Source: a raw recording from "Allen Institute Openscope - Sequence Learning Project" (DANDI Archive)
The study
Head-fixed mice on a running wheel passively watch three 2 s greyscale natural movie clips (A, B, C) while four visual cortical areas are imaged at two depths each. Random-order sessions come before and after training on fixed A-B-C.

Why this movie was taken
One of many recordings made to compare responses across areas and training; not chosen for what it shows. Random-order session after 3 recorded training sessions, 37 min in. Awake male mouse 703100, 143 days, Cux2-CreERT2;Camk2a-tTA;Ai93(TITL-GCaMP6f). Two-photon, one plane, lateromedial visual cortex (LM), 165 µm deep. GCaMP6f in upper-layer excitatory neurons brightens when a cell fires. Left: fluorescence, fixed contrast. Right: same field as dF/F against each pixel's median in this clip, black 0% to white +86%, smoothed; flickering speckle is noise, and steady activity is hidden. 161 frames over 59.58 s, about 0.37 s each (4 raw frames averaged); 1.2 µm pixels; motion-corrected; may be rotated or mirrored. Onsets (s): grey -1.2, A 0.8, C 2.8, A 4.9, C 6.9, C 8.9, A 10.9, A 12.9, A 14.9, grey 16.9, grey 18.9, B 20.9, grey 22.9, A 24.9, C 26.9, B 28.9, A 30.9, grey 32.9, B 34.9, B 36.9, B 38.9, grey 40.9, B 42.9, C 44.9, A 46.9, A 48.9, B 50.9, grey 52.9, grey 54.9, B 56.9, B 58.9. Running throughout, 3 s means 17-30 cm/s.

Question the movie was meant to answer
Which cells, if any, change fluorescence, when, and is this related to particular clips, grey screen or running?

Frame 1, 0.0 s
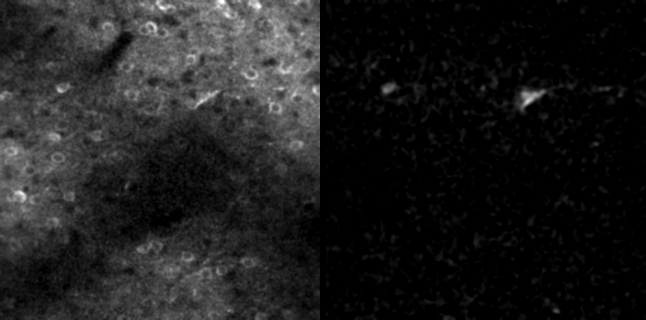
This is layer 2/3 of area LM, a higher visual area that receives much of its drive from primary visual cortex. The labelled cells are Cux2-lineage excitatory neurons. Many somata appear as rings because GCaMP6f fills the cytoplasm and is largely kept out of the nucleus, while the haze between them is mostly fine dendrites and axons. The large dark central zone and the short dark streak above it are probably shadows or cross-sections of blood vessels that absorb light. When a neuron spikes, calcium enters through voltage-gated channels and GCaMP6f brightens within a fraction of a second, then fades more slowly as calcium is cleared. In other recordings, such layer 2/3 cells fire sparsely and selectively, and running can change their gain. The test here is whether particular neurons follow clips A, B or C, the grey screen, or none of these, while the mouse runs throughout.

Now, 1.2 s into grey and before the first A, nearly all of the population sits near its median. Two structures stand above it: a compact soma-sized spot matching a labelled cell, and a stronger wedge with a slanting process beside the dark zone, probably a soma with its dendrite. Both could be spontaneous firing, a response to grey, or decay from earlier activity; one frame cannot say which.

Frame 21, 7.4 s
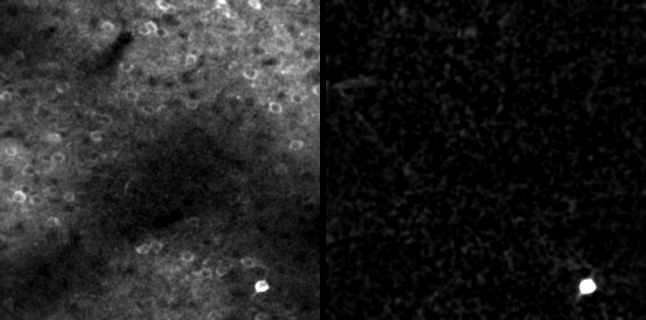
A different small set of neurons fires at each moment, and three of them already look tied to a clip. A left soma lights up strongly 0.7 s into the first A, with a thin dendrite beside it, clears over about a second, and fires again 0.7 s into the second A; it stays near its median through C. A top-edge soma fires slightly earlier, 0.3 s into both A clips. A lower-right soma near the edge of the field lights up 0.6 s into the first C, is near its median by that clip's end, stays dark through the second A, then is brighter still 0.5 s into the second C. Spikes early in each clip would explain this, although two trials could still be coincidence.

Both structures active during grey have gone dark well before A starts, as expected if their calcium was being cleared. As the first C ends, two compact structures on the left brighten, one with faint processes; one trial cannot show selectivity. Running accompanies all of this, so running alone probably does not explain why different cells take turns, though it may raise gain.

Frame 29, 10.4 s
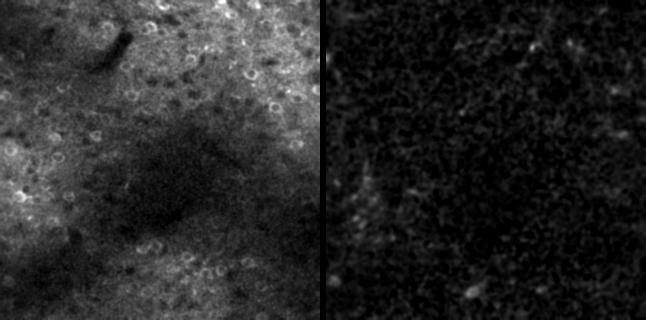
The lower-right neuron fires again early in C, its third C trial in a row, which strengthens the case for a C-linked response. Its calcium signal falls from 0.5 s into the second C, is nearly gone by 1.7 s and dark as the third C starts, then returns 0.4 s into that clip. It is faint again by 1.2 s. The repeated rise and clearance suggest a burst locked to C's opening rather than sustained drive. Back-to-back C clips did not abolish it, but B is still untested. The left A neuron stays dark through both C clips, as a clip-selective cell should.

The lower-left neuron seen at the end of the first C lights up again at the C-to-C boundary, with thin dendrites visible around its compact body, and decays within about a second. Because GCaMP6f lags spiking, late-C spikes are more likely than a reaction to the new clip. Its compact neighbour nearer the dark zone brightens alongside it, more weakly than before.

By 1.5 s into the third C, a lower-middle soma is modestly raised and the diffuse neuropil signal has climbed about 7% above its usual level. Inactive rings keep their outlines, so widespread weak activity in dendrites and axons is likelier than a change of depth.

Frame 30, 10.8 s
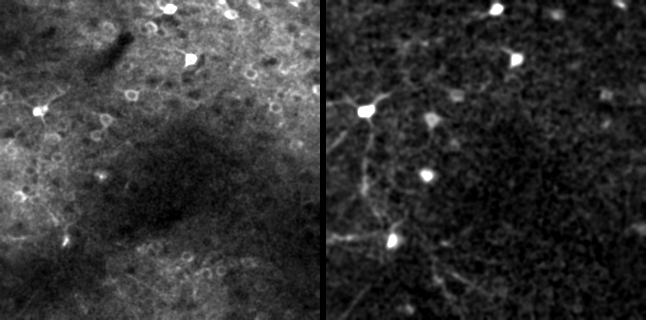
Many widely separated neurons fire together within one frame at the C-to-A boundary, far beyond the sparse activity so far. About 35 bright structures appear where a typical frame has two, somata and their connected dendrites brighten at once, and the neuropil haze rises about 16% above its usual level. A synchronous burst explains this best, as calcium would enter somata through spikes and dendrites through back-propagating spikes.

Axial brain movement is a weaker alternative. A triangular soma appears where little was visible before, but the ring-shaped cells that stay inactive keep their sharpness and contrast, and no part of the field darkens as it should if the plane had moved into different tissue. A small shift cannot be excluded.

The lower-left neuron and the compact cell nearer the dark zone are the pair seen at the previous C endings, so their share is probably the usual late-C firing. The other cells have no such record. An A-onset response is unlikely, because A has barely begun and earlier A onsets showed nothing similar. Brief pathological synchrony is known in some Ai93 mice, though rarely in this Cux2 genotype (1 of 7 mice; PMC5604087); a single event cannot identify it.

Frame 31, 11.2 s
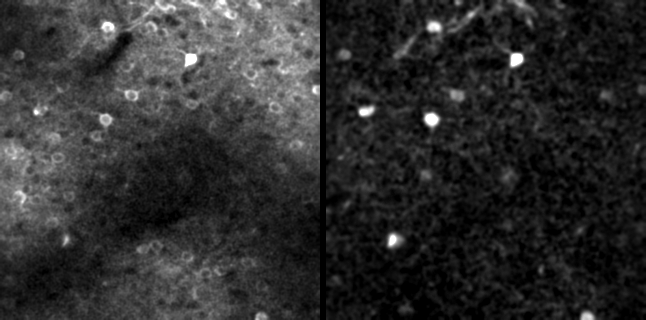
The synchronous event begins to break up within about 0.37 s, but new cells join as others drop out, so activity is passing between neurons rather than simply switching off. The left triangular soma shrinks to a small irregular patch and loses its dendrites, the compact cell nearer the dark zone almost vanishes, and the soma at the top edge is gone. Short bursts followed by GCaMP6f clearance, fastest in thin dendrites, could do this. Inactive ring-shaped cells still hold their outlines, so a large axial movement is unlikely, though a small one could add to the triangular cell's change of shape.

The lower-left soma and the bright soma above the dark zone stay bright, as residual calcium or continued spiking would produce. Two ring-shaped neurons, one upper-left and one above the compact cell, now brighten strongly. Both had faint outlines before, so firing is likely. Oblique dendrites appear near the upper cell.

A begins 0.3 s earlier, but one frame during such a burst cannot establish an A response. A soma at the lower-right bottom edge also brightens. It lies about 35 µm from the C neuron, which stays dark, so C selectivity is untouched.

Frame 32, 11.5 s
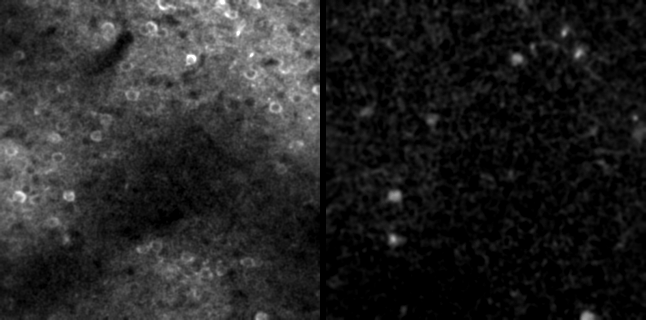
Most of the burst has collapsed by 0.6 s into A, and the neuropil haze has dropped back to about 5% above its usual level. The upper-left soma is at its median again, the strongly lit ring below it is only faintly raised, and the oblique dendrites are gone. So rapid a loss is steep for GCaMP6f, but the cells that never joined the burst look the same before, during and after it, which favours an end to spiking over a return of the imaging plane. The bright soma above the dark zone dims from a filled body to a ring, as calcium decay would produce.

The left A neuron, above the fading lower-left cell, now brightens. This is its third A trial in a row and at its usual time, but it rises only about 65% above baseline against 160% or more before. The preceding burst may have left the network less excitable, or this may be ordinary trial-to-trial variation. Two compact upper-right spots, without clear rings, may be processes or cell edges.

The bottom-edge soma at lower right stays raised for a second frame, while the nearby C neuron remains silent in A.

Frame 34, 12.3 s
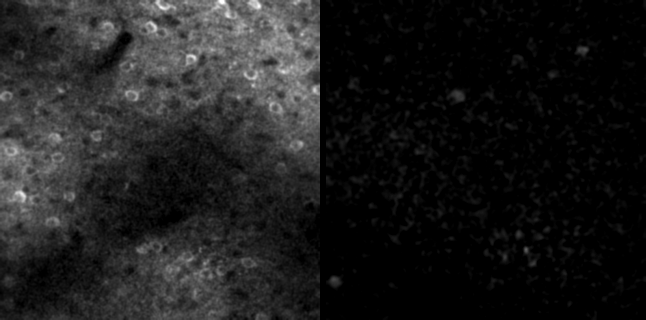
The network settles to near its median by 1.4 s into A, with calcium being cleared and the neuropil haze falling slightly below its usual level. The soma above the dark zone keeps its position and ring shape while fading stepwise over about 0.7 s, as expected if its spiking has stopped. The soma at the lower-right bottom edge also dims to baseline in two steps, so its A signal was a brief transient.

The left A neuron drops almost to baseline within 0.37 s, together with the lower-left cell below it. Its signal was small on this trial, so a few early-A spikes followed by clearance would be enough; after stronger A responses it took about a second to clear.

Two other somata, a ring-shaped one just above the dark zone's upper-left edge and one at the lower-left edge, are weakly raised in both later frames. Their persistence suggests a few mid-A spikes or slow clearance after the burst, but one trial cannot establish selectivity.

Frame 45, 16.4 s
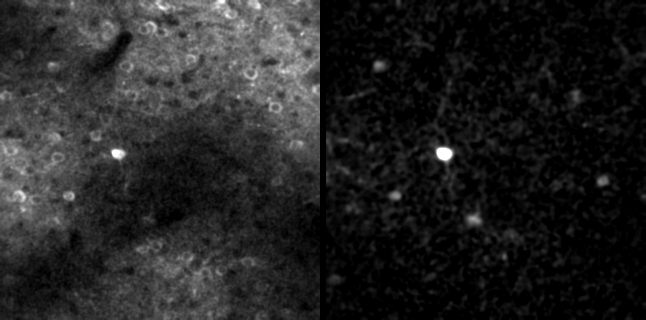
The left neuron is now a strong A candidate, having fired in all five A trials so far. Its soma is strongly lit 0.5 to 0.9 s into one A, loses most of that signal within 0.37 s, and is low as the next A starts. It peaks again 0.7 s into that clip and is dim by 1.5 s. A small second bump 1.6 s into the first of these clips suggests a few later spikes. Its ring stays in place throughout, so spiking followed by calcium clearance explains the repeats. B is untested.

Late in the last A, a second neuron at the dark zone's edge becomes intensely bright, with faint dendrites above and below, probably a strong burst. An upper-left soma fires just before it and is already fading. Neither fired in the earlier A clips, so A drive is not established. A branched upper-right dendrite and an angular soma appear briefly at one A onset, and another angular soma early in the next A; each is seen too rarely to judge.

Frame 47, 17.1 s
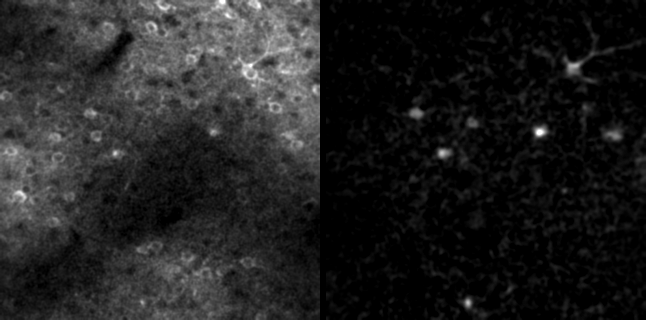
The strongly bursting neuron at the dark zone's left edge stops firing as A gives way to grey. Its soma stays intensely bright in two successive frames, its faint dendrites fading first, then falls to a modest level 0.2 s into grey, as calcium clearance after a late-A burst would produce.

A different set of neurons now lights up. A soma left of the dark zone was already rising before A ended, so it cannot be answering grey. An upper-right neuron appears within one frame, with branching dendrites radiating from an angular body, and a compact soma at the dark zone's upper edge brightens beside no earlier signal. Spikes that also invade the dendrites could do this. The angular body overlaps a ring-shaped soma, so it may be a cell lying just above or below that ring and normally too dim to see. Inactive rings elsewhere keep their contrast, which makes a shift of the imaging plane an unlikely cause. With so little grey elapsed, late-A firing or a response to the clip's offset are both possible; a second A-to-grey transition would help.

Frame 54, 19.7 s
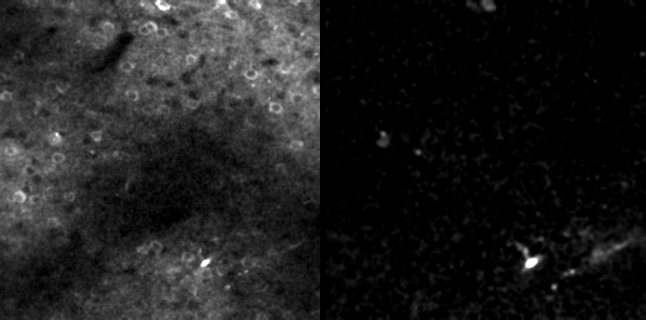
Grey first quiets this population, then activity returns without any visual change. Almost all the cells lit at A's end drop to their medians by 0.6 s into grey, and the neuropil haze sinks about 7% below its usual level by 1.0 s, as expected when visual drive is removed. The upper-right body and its dendrites, and the compact soma at the dark zone's upper edge, were active for about one frame. That brevity suits a short offset response or a last spike of A, but one transition cannot decide.

About 2 s into grey, a lower-middle structure starts to brighten, becoming intense over the next 0.7 s. Its compact, elongated body and short branch are smaller than the ring-shaped somata, suggesting the edge of a soma or a dendritic branch point filling with calcium. Beaded spots and a slanting process nearby may be dendrites, perhaps of other cells.

The stepwise rise fits repeated spiking, and inactive rings hold their contrast meanwhile. Since grey simply continues at 18.9 s, a stimulus-onset response is unlikely; spontaneous or running-related activity is possible. The left and top-edge somata also brighten modestly.

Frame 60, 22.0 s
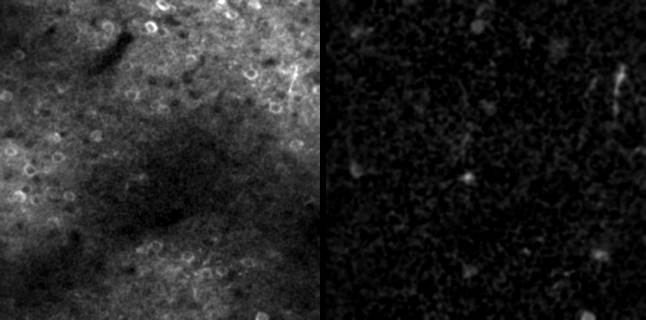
The strong grey-period activity ends before B can explain it. The lower-middle structure stays intense until 20.1 s, then falls in two steps and is low as B begins at 20.9 s. Clearance after a burst would do this; the left soma fades on a similar schedule while inactive rings keep their outlines. The slanting lower-right process gives way to a diffuse, soma-like patch that stays modestly raised into B, probably a slightly out-of-focus cell; its activity predates the clip.

The neuropil haze, which crept back during the second half of grey, rises to about 4% above its usual level as B starts, so the clip brings broad weak drive. Few somata fire strongly in its first 1.1 s. A soma at the dark zone's upper edge fills brightly 0.7 s in, then is nearly at its median one frame later, as a brief burst would leave it. By 22.0 s a straight, beaded upper-right dendrite, a compact spot within the dark zone and left and bottom-edge somata appear, too newly to call B-selective. The left A neuron and the lower-right C neuron both stay silent, the first sign that neither answers every clip.

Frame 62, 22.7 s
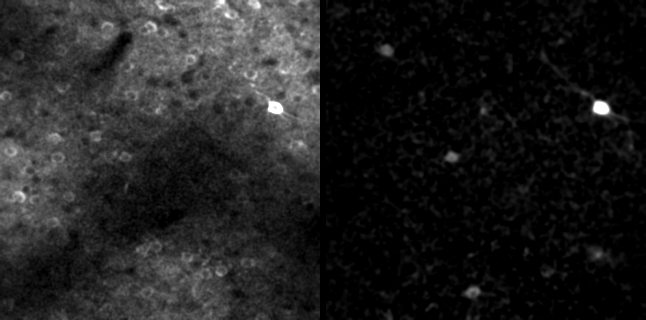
One neuron on the upper right fires what is probably a strong burst late in B, about 1.8 s into the clip. Its soma was already a ring at the same place and near its median at 1.4 s. Within 0.37 s it saturates, and thin dendrites light up on opposite sides, the longer one running up and away. Calcium entering the soma with each spike, and the dendrites as spikes back-propagate, explains this better than movement. It lies about 60 µm from the upper-right cell seen at the A-to-grey transition, so it is a different neuron. One B trial cannot show selectivity; the later B clips can test it.

The straight dendrite and the compact spot in the dark zone had already gone by 1.4 s, when the population was almost silent, so neither marks sustained B drive. Three weaker somata now brighten with the upper-right one: a ring near the upper left, one at the dark zone's left edge and one at the bottom. Inactive rings do not change, so all four are probably firing at the same late moment of B. The diffuse lower-right cell stays modestly raised from before B.

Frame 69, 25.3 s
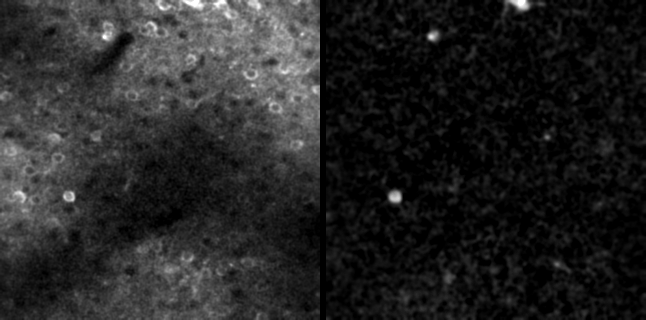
Grey again quiets this population, and the return of A recruits the left A neuron for the sixth time in six trials. The upper-right neuron stays saturated 0.2 s into grey though its dendrites have already faded, falls to a faint ring by 0.6 s, then reaches its median, as calcium clearance after a late-B burst would do.

At 0.2 s into grey, the bottom soma that had begun to rise late in B peaks. The angular upper-right body with a dendrite and the compact soma at the dark zone's upper edge, both seen when A gave way to grey, brighten again for about one frame. Because this grey followed B, an offset response is now likelier than late-A firing. Silence from about 0.9 s into grey until A, with the haze about 5% low despite running, shows that running alone does not drive these cells.

At 0.4 s into A, somata left of the dark zone, beside the dark streak and at the top edge brighten together. The left and top-edge cells are the earlier A pair. The one beside the dark streak also fired in the first A; both of those clips followed grey, so recent rest may boost it, though two trials prove little.

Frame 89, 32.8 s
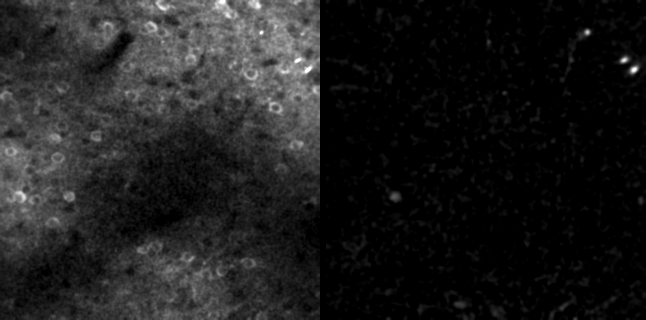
The left A neuron fires early in its seventh A clip out of seven. It peaks 0.8 s into the first A here, is falling by 1.2 s, stays near its median through C and B, then saturates 0.8 s into the next A, with dendrites lit on several sides, and is almost cleared by 1.9 s. The peaks after grey and after B are about equal, so the clip, not what preceded it, sets the response.

C recruits other cells. At 0.7 s the lower-right C neuron fires in its fourth C trial, joined at 1.0 s by a triangular lower-middle neuron. Late in C, the lower-left cell and its compact neighbour nearer the dark zone light up, the pair seen at earlier C endings. They start before the clip changes, and these endings led into A, C or B, so late-C drive is likelier than a response to the next clip.

Two top-edge somata fire mid-B. As B ends, the bottom soma saturates while the upper-right and upper-left rings rise weakly, repeating the late-B group of the first B. Bright paired dendrite-like spots appear late in A, without enough trials to judge.

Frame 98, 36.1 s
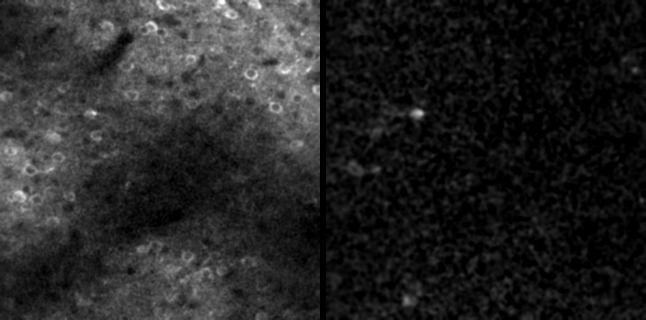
Grey lowers the background activity again, but it does not silence every cell. The neuropil haze sits 2 to 5% below its usual level, and the A neuron clears to baseline by 0.6 s into grey. At 0.2 s the upper-right cell and the compact soma at the dark zone's upper edge rise briefly, weakly this time, for the third clip-to-grey transition in three.

A lower-left bottom soma and a lower-left edge soma then brighten. The bottom one saturates by 1.0 s, is still bright just after B starts at 34.9 s and fades over the next second, so a grey-period burst followed by calcium clearance is likely. It lies well away from the late-B bottom soma. The edge cell peaks at 33.9 s and fades earlier. Neither is answering B, and one trial cannot separate a grey response from spontaneous firing.

The paired upper-right spots that lit late in A dim as grey begins, brighten again to 34.3 s, then collapse by B onset. Their shared time course suggests two processes of one cell.

About 1.2 s into B, the haze rises about 6% and a compact body left of the dark zone's top brightens, probably a brief B response.

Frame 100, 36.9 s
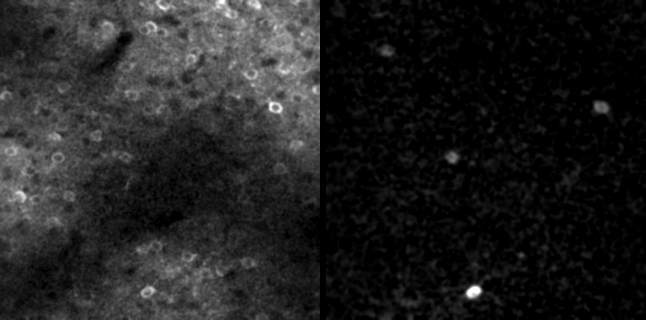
Late B again brings its own sparse set of neurons into activity, just as the second B of this run is due to start. The plane is almost at its median 1.6 s into the first of the run. Within the next 0.37 s a bottom soma saturates, while an upper-right soma, one at the dark zone's left edge and, weakly, one near the top left brighten. These are the same four cells that rose together late in the first B, and the bottom and upper-right ones also rose late in the second, so this is the third B trial out of three. Their rings hold position, so spiking late in B is the likely cause. GCaMP6f lag and the shared boundary make the new clip an unlikely one.

The upper-right neuron responds more weakly than in the first B and without visible dendrites, while the bottom soma is at least as bright. The timing is therefore reliable even though the number of spikes probably varies between trials.

The compact body lit 1.2 s into B is gone within 0.37 s, consistent with a few spikes rather than sustained firing.

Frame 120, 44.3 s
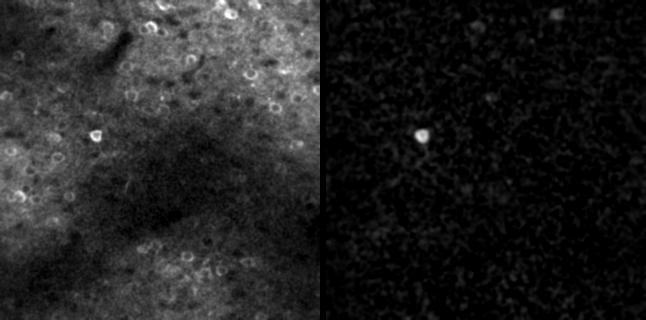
The late-B group fires at the end of both B clips completed here, so it has now fired in all five B trials. The bottom and dark-zone-edge somata lead late in the second B of the run, with the upper-right and upper-left rings weaker. In the third, the upper-right soma brightens at 1.7 s and saturates by the end, with its dendrites lit and the bottom soma bright beside it. The upper-right soma's fall to a faint ring within 0.8 s of grey is calcium clearance. Its darkness now, 1.4 s into another B, fits the same late timing.

A compact body inside the dark zone lights about 1 s into both clips, as in the first B of the movie, and a top-edge soma fires 1.3 s into the third, as it did in an earlier B. B therefore recruits different cells at different moments.

The compact soma at the dark zone's upper edge again rises at grey onset, while an upper-left neuron brightens briefly before the population falls quiet.

Now a left soma is bright where a ring already lay, so a burst is likely. It lies about 80 µm from the left A neuron, which is silent, so A selectivity is unaffected.

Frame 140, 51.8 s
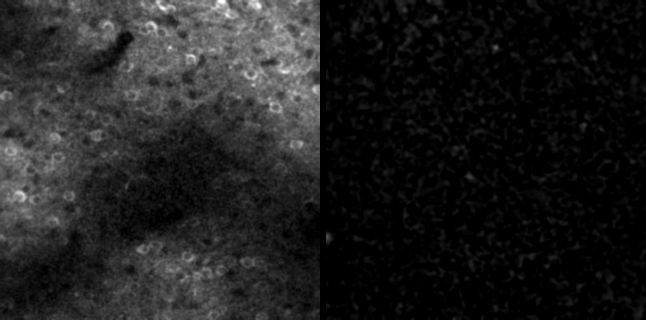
The C neurons fire in sequence again within one C clip, after the late-B group has closed the previous clip for the sixth time in six. The lower-right soma saturates 0.5 s into C, with dendrites lit around it, probably because spikes spread back into them. It has now fired early in all five C clips and in no other clip or grey. At 0.9 s the triangular lower-middle neuron joins, as in the previous C but not in the first three, so it is less reliable. As C ends, the lower-left cell lights up with branching dendrites while the compact cell nearer the dark zone rises only weakly, the fifth C ending in five.

The left soma that burst in mid-to-late B has cleared by early C. The left A neuron then saturates 0.8 s into the first A and from 0.6 to 1.4 s into the second, with dendrites lit, making nine A trials out of nine. The top-edge A neuron fires 0.3 to 0.4 s into both, slightly ahead of it. By 0.9 s into B the plane is nearly silent despite running.

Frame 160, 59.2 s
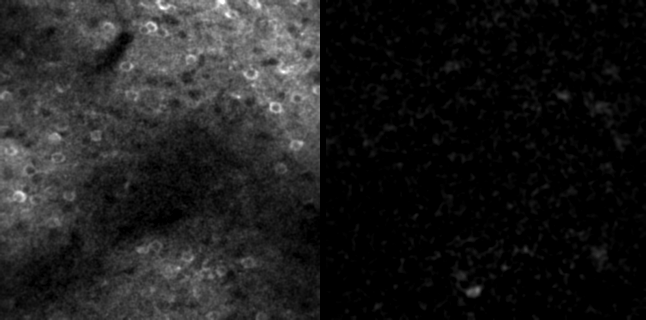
The late-B group repeats twice more, so it has followed the end of every one of the eight B clips completed. Just as B ends at 52.9 s, the bottom soma saturates as a clear ring while the upper-right and upper-left rings rise weakly. All are dark 1.2 s into the next B, rise together as it ends, and the bottom soma is weakly raised 0.3 s later, as residual calcium would be. The bottom soma is not the one that fired during an earlier grey; that cell lies about 80 µm away.

The compact soma at the dark zone's upper edge fires strongly 0.3 s after B gives way to grey, its fifth clip-to-grey transition in five, but not when grey simply continues. It therefore signals the loss of the clip rather than grey itself.

The compact spot in the dark zone and the body left of its top glow faintly 1.2 s into B, near their earlier times.

The beaded lower-right structures active in the first long grey brighten twice here, around 54.0 s and 56.6 to 57.0 s, at different delays and into B. They are probably processes of one spontaneously active neuron. Running continues throughout, so it does not set this timing.

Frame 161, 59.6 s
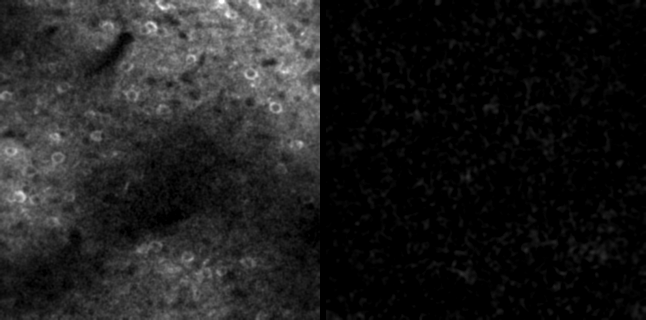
The late-B group finishes clearing its calcium, and nearly the whole visible population is at its median 0.7 s into the last B. The bottom soma's weak signal disappears within 0.37 s and the upper-right soma's fainter one is lost in the speckle, as expected if late-B spiking had stopped and the new clip was not driving them. Other ring-shaped somata keep their outlines.

The soma at the dark zone's upper edge that filled brightly 0.7 s into the first B shows no clear rise at the matching moment, so that burst was not a reliable B response.

The mouse is still running, so this silence again argues against running alone as the driver. Overall, separate small groups of neurons follow early A, early C, late C and late B on every completed trial, one cell marks the change from clip to grey, and the strongest grey-period firing looks unrelated to any stimulus change.

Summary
Layer 2/3 excitatory neurons in LM fire sparsely here: at most moments a few cells rise above their medians while the rest stay quiet. Spikes admit calcium, GCaMP6f brightens, and the signal usually clears within about a second, sometimes with dendrites lit briefly.

Small groups take turns at fixed moments of a clip. A left neuron peaks 0.6–0.9 s into all nine A clips, weakly only at 11.5 s, and is silent in B and C; a top-edge neuron fires just before it in eight. A lower-right neuron fires early in all five C clips (3.4, 7.4, 9.3, 27.6, 45.4 s), and a lower-left neuron with a compact neighbour as every C ends. A bottom and an upper-right neuron fire late in all eight completed B clips, usually with two others. A compact soma at the dark zone's upper edge fires 0.1–0.4 s after all five clip-to-grey changes, strongest at 17.1 and 53.2 s.

Grey lowers the neuropil signal by about 4–6% in the first 2 s after a clip, with slow recovery. Some cells still burst in grey (19–20 s, 33–34 s). A synchronous event recruits about 35 structures at 10.8 s. Inactive cells keep their outlines throughout, so large axial movement is unlikely. Nearly all cells are at baseline by 59.6 s.

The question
Yes, for a small set of cells. Responses locked to A, C, B or clip offset recur on essentially every trial, always at the same moment and place. Far more cell–stimulus pairings repeat with the true stimulus times (32) than when the recording is shifted against them (1–11). Amplitude varies between trials more than timing does. Strong firing late in grey (19.7, 33.9 s) follows no stimulus change and is probably spontaneous. The mouse runs throughout, and active and silent frames alternate within seconds, so running does not drive these cells by itself; speed averaged over 3 s shows no clear relation to overall fluorescence. Without rest, its gain effect cannot be judged. One session cannot show what training changed.

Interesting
1. Cells fire at different moments of the same clip: in C, one early and another at its end. In mouse V1, too, single neurons answer natural movies in sparse, precisely timed episodes (PMC8397750). The population may mark time within a clip, or each cell may detect a feature appearing then. Sure of the repeats, unsure of the cause; each frame averages 0.37 s, so the last moments of a clip and its ending cannot be fully separated. Test with clips reversed or cut short; firing that follows the moved feature would favour feature detection.

2. One soma responds to clip-to-grey changes after either A or B, but not when grey continues or B or A follows another clip, apart from a modest rise during the 10.8 s event. It probably signals loss of contrast or a luminance step. Moderately sure, from five transitions. Test with grey of different luminance and clips faded out slowly.

3. The 10.8 s event lights somata, dendrites and neuropil together over about a second, partly in different cells from frame to frame. It could be a spontaneous synchronous burst or a rare abnormal event; epileptiform events were seen in 1 of 7 mice of this Cux2 genotype (PMC5604087). Low confidence from one event. Test by looking for repeats over the session, with local field potential and a structural red marker to track depth.

